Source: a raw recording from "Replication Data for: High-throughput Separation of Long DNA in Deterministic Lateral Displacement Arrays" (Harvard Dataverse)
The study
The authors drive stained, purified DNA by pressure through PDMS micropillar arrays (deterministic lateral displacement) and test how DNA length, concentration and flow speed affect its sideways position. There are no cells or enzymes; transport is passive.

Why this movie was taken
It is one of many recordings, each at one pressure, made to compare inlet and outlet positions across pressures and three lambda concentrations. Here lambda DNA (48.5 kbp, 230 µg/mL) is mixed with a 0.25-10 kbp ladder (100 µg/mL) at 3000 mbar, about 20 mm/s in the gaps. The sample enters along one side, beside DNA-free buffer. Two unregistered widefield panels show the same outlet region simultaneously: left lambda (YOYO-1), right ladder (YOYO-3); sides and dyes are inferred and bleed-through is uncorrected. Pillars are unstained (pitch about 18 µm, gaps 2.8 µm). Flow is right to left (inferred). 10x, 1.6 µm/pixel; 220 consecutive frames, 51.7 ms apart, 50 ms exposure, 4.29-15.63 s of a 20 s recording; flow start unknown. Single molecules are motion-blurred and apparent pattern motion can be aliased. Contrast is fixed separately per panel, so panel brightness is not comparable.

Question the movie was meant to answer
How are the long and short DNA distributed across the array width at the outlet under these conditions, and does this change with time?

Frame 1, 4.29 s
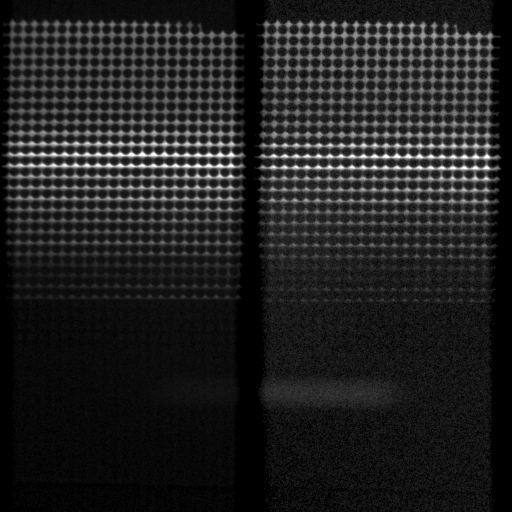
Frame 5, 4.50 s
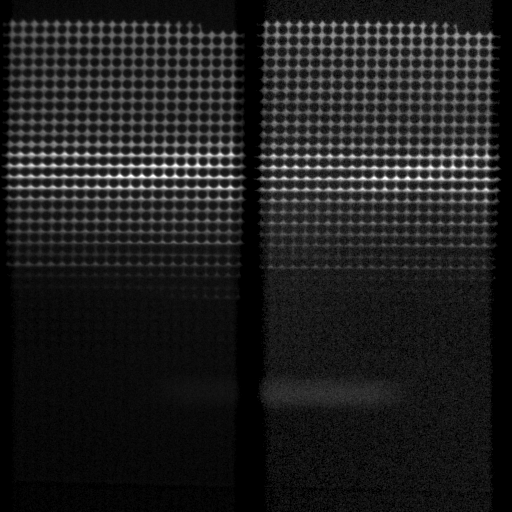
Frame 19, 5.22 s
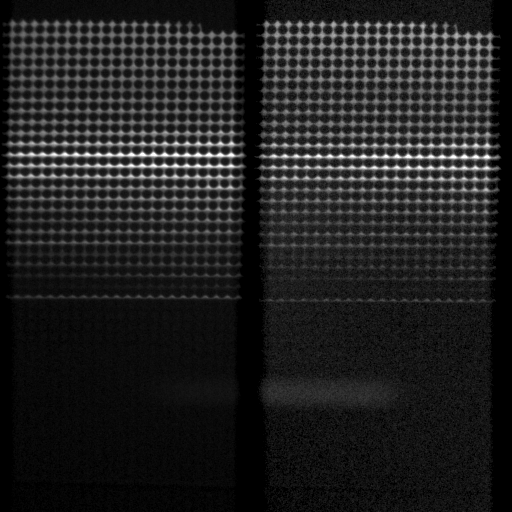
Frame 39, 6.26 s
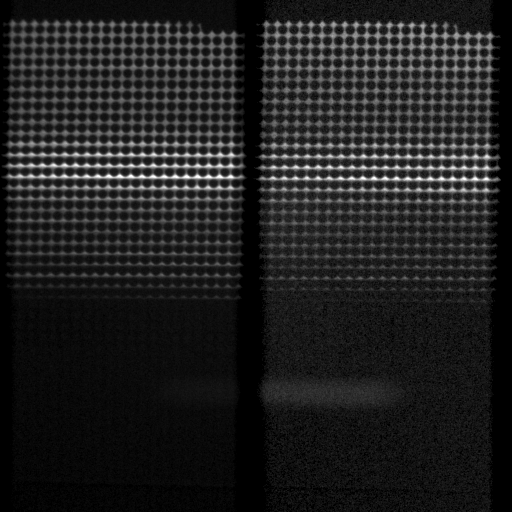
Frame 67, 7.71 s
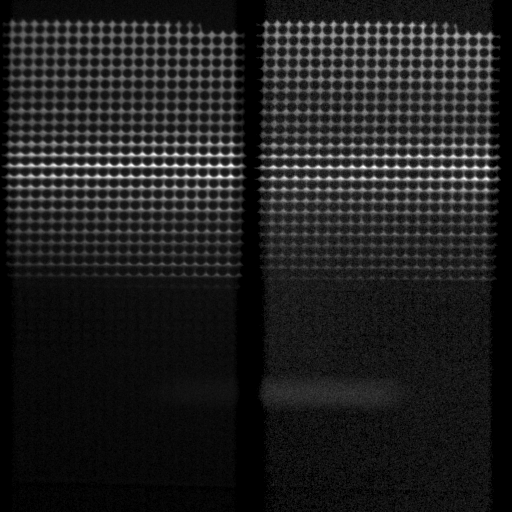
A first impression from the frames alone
Tail strands repeatedly stop at the same outermost lane, a soft ceiling on sideways displacement. The notes describe the tail limit as wandering, with no lane acting as a fixed barrier. Compared lane by lane in the close-ups, the farthest clear lane looks the same at 4.29, 4.91, 5.22, 6.26, 8.07, 8.79, 11.49, 11.75, 12.21, 12.83, 13.35 and 15.27 s. Many of these are separate excursions, and several are isolated strands crossing empty lanes. Only faint DNA appears one lane farther (8.17, 12.37 s). The inner limit varies freely, but the outer one saturates. By inference, an accumulated maximum displacement (inlet boundary plus full bumping path) or the outer reach of upstream folding caps the excursions. A fluctuation with no cap should give a more graded outer edge.

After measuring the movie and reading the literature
DNA stream ends abruptly at one pillar lane
At the highest pressure the flickering edge of a long-DNA stream often reaches one particular lane between the pillars but goes further in only about one in eight to twelve of those frames, stopping four to five lanes short of the array's far wall; why it stops there is not known.

The array sorts DNA sideways: molecules that keep bumping stay in one tilted lane between pillar rows, and molecules that do not fall back towards the sample side. At 3000 mbar the outer part of the lambda stream flickers. The reader claimed that this flickering edge has a ceiling.

The cause could not be tested: there are no inlet recordings, no flow maps and no repeats. What follows establishes the edge, not its origin.

The edge is there. Its outermost lane is y297 in 108 of 220 frames and the next lane in 10 of 220. The chance of going further falls from 0.63 to 0.085 in one lane, or to 0.12-0.13 if bright objects beyond are counted. Mean signal drops to 0.08 of the previous lane. The ceiling survives all usable thresholds, but the single-lane pile-up does not: at high thresholds an inner lane is commoner, and per-lane medians fall more gradually. So the ceiling is firm for total DNA and softer for the typical frame. Strands passing truly empty lanes are rare (1 of 92 frames). The two panels are proportional and count once. Averaging runs along the lanes and cannot create a sideways cut-off; the excerpt could miss rare excursions.

Contrast stretching changed what lies beyond. The array has 30 pillar rows ending at y about 345-357; most of the dark area is outside it. The stream stops four or five lanes short of the far wall. Those lanes are open: bright objects, presumably aggregates, run through two of them.

In the other movies an edge short of the wall appears in 2 of 4: about two lanes short at 100 mbar, five or six at 2000 mbar with half the lambda DNA. At 50 and 10 mbar the stream reaches the wall or its last lane, and at 10 mbar it tapers. The order is not monotonic with pressure, and concentration is confounded.

My reading is that lanes make the edge sharp, since DNA can drop back but seldom moves out. Why it stops short is open: altered flow near the stepped wall (a known boundary problem in such devices), a shifted inlet stream, or upstream waves. The full-bumping limit matches numerically (25.4 lanes against lane 26), but only for DNA hugging the sample wall.

The source paper (PMC9611613) reports stream fluctuations and outlet distributions; the text read does not mention this limit. It is real, useful for placing an outlet, and mostly device physics.

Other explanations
1. Full bumping path (reader's first idea), about 20%. For: 22.9 mm, N=50 and a pitch of 18 µm give 25.4 lanes; y297 is lane 26 from the sample wall. Against: the inner plateau is about 9 lanes wide (taken as undisplaced DNA), so fully bumped DNA should end in lane 26 or beyond, up to the wall, and at 10-50 mbar it does. It survives only if DNA hugging the sample wall alone stays displaced, or the inlet stream is much narrower.
2. Inlet sample/buffer edge shifting with pressure or concentration, about 25%. Could give a sharp edge at a different lane per run. Not testable: no inlet movie offered.
3. Outer reach of upstream elastic waves (reader's second idea), about 15%. For: edges flicker at 2000-3000 mbar. Against: a steady 100 mbar edge is equally sharp (ratio 0.06), although its lanes also vary slowly (CV 0.27-0.51).
4. Local clog or defect upstream, about 5%. Against: bright objects run freely in y319 and y341, crossing the view within two frames, and two other movies show the edge at other lanes. Not excluded far upstream.
5. Detection or illumination edge, under 3%: pillar shadows and objects are visible beyond it, and lower thresholds do not remove it.

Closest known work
PMC9611613 (opened): nearest; same dataset, reports displacement and lateral fluctuations of the stream in time. Left as new: the lane-resolved outer limit, its empty lanes before the wall, and its different position in five recordings.
PMC11506467 (opened, passages): posts at uncorrected DLD boundaries have a different critical diameter; similar proposed cause, but cells, no DNA, no lane cap.
PMC10603618 (opened, passages): viscoelastic DNA waves in pillar arrays; notes that DLD boundaries can add lateral flow; no stream cap in passages read.
PMC10893274 (search abstract only): DNA waves by array geometry.
PMC5827740 (search abstract only): viscoelasticity shifts DLD critical size with flow rate; not DNA edges.

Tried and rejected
Smooth decaying tail in the main movie: rejected on means and step-out chance (0.63 to 0.085), though medians are more graded. Cap vanishing at low threshold: not seen down to 0.4-0.5; below about 0.3 noise dominates. Saturation: none. Ladder panel as independent confirmation: rejected. Wide DNA-free buffer zone: rejected, pillars end at y about 345-357. 'Equally sharp edge in all movies': rejected by; 10 mbar tapers and 50/10 mbar end at the wall. Monotonic retreat with pressure: rejected, 2000 mbar stops earlier than 3000.

